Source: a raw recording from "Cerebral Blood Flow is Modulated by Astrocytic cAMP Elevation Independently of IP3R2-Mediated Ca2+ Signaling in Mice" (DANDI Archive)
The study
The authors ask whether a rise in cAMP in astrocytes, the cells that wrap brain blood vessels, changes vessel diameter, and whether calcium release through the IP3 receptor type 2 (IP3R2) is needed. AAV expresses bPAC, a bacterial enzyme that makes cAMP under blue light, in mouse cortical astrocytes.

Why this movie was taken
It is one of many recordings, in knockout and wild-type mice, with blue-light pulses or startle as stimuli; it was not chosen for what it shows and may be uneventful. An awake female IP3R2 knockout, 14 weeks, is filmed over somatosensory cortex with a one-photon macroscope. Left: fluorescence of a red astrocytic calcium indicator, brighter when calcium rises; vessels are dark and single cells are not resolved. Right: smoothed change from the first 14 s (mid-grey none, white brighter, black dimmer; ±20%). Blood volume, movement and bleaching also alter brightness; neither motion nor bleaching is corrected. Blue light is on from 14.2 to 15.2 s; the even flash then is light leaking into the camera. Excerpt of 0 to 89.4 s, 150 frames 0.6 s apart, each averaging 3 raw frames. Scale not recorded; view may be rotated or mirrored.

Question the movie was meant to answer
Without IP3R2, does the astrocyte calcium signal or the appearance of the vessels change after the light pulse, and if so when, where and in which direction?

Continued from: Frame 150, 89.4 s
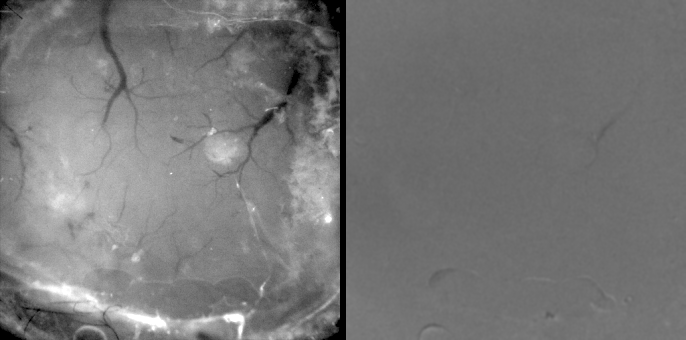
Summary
Astrocytes tile the cortex and wrap its vessels, while mural cells set vessel calibre. Light-activated bPAC should raise astrocyte cAMP, which this movie does not report; these animals lack IP3R2, the main known store-release route for astrocyte calcium.

Before the light, both surface vessel trees already swing together by about half a percent, filling slightly by 2.4 to 4.2 s and returning near average by 13.8 s, while the cortex dips and recovers by 1 to 1.4%. The jump at 14.4 to 15.0 s is leaked blue light. From 15.6 s the cortex brightens without a travelling front, peaking near 16.8 s at about 7% on one side and under 2% on the other. It fades to near baseline by 20.4 s, rises again on the same side at 21.6 to 22.2 s, and the regional excess is gone by 23.4 s.

The trunks probably fill near 18, 24 and 29 s and lose blood between. They swing most strongly at 40.8 to 43.8 s, rest until about 60 s, lose blood again at 64 to 70 s and refill by 71.4 s. The cortex steps to 2 to 3% below baseline by 29 s and then drifts only slightly, so bleaching alone fits poorly; changing tissue blood probably adds to it.

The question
The movie answers this partly. Without IP3R2, the candidate calcium response is a brief increase, beginning by 15.6 s, peaking near 16.8 s and over by about 23 s, strongest on one side of the cortex. It is probably evoked by the light: a second recording from this animal repeats it in the same place, larger, and two other knockouts and one wild-type mouse also brighten after the pulse. In a startle session of this animal, brief rises reach only about 1% without this one-sided pattern, which argues against arousal alone. A rise that grows after the light ends fits calcium better than fading photoswitching, which several red indicators show (PMC13167472), but less tissue blood could contribute.

The vessels show no sustained dilation or constriction. Their swings go both ways; those just after the light are close to baseline size, and the larger ones come 25 s or more later and reverse. The trunks lie near rest at 15.6, 55.2 and, apart from one forked-trunk segment, 89.4 s. A small or deep-vessel response can't be excluded. Without a no-bPAC comparison, and with one wild-type recording, nothing here shows what cAMP or IP3R2 does.

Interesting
First, the response is uneven: the left-right difference reaches about 5%, against less than half a percent before the light. The leaked light was no stronger on that side. Uneven bPAC or indicator expression, or uneven blue light in the tissue, could cause it, and the other movies show similar unevenness. I am confident of the pattern, not its cause. Mapping expression and delivering light from another angle would test it.

Second, separate vessel trees change together almost throughout, with or without stimulation. This suggests a shared drive on mural cells, such as arousal or vasomotion. I am confident of the synchrony, but not of its cause or rhythm. Pupil, whisker and blood-pressure recording, with labelled plasma to measure diameter, would test it.

Third, at 68.4 s the cortex dims by 2% and a blurred network of finer vessels darkens while the trunks stay bright, so deeper vessels or small veins probably fill while the trunks do not. Confidence is moderate, because the brain had just moved and the window borders dim too. Haemodynamic correction and two-photon imaging at depth would decide.

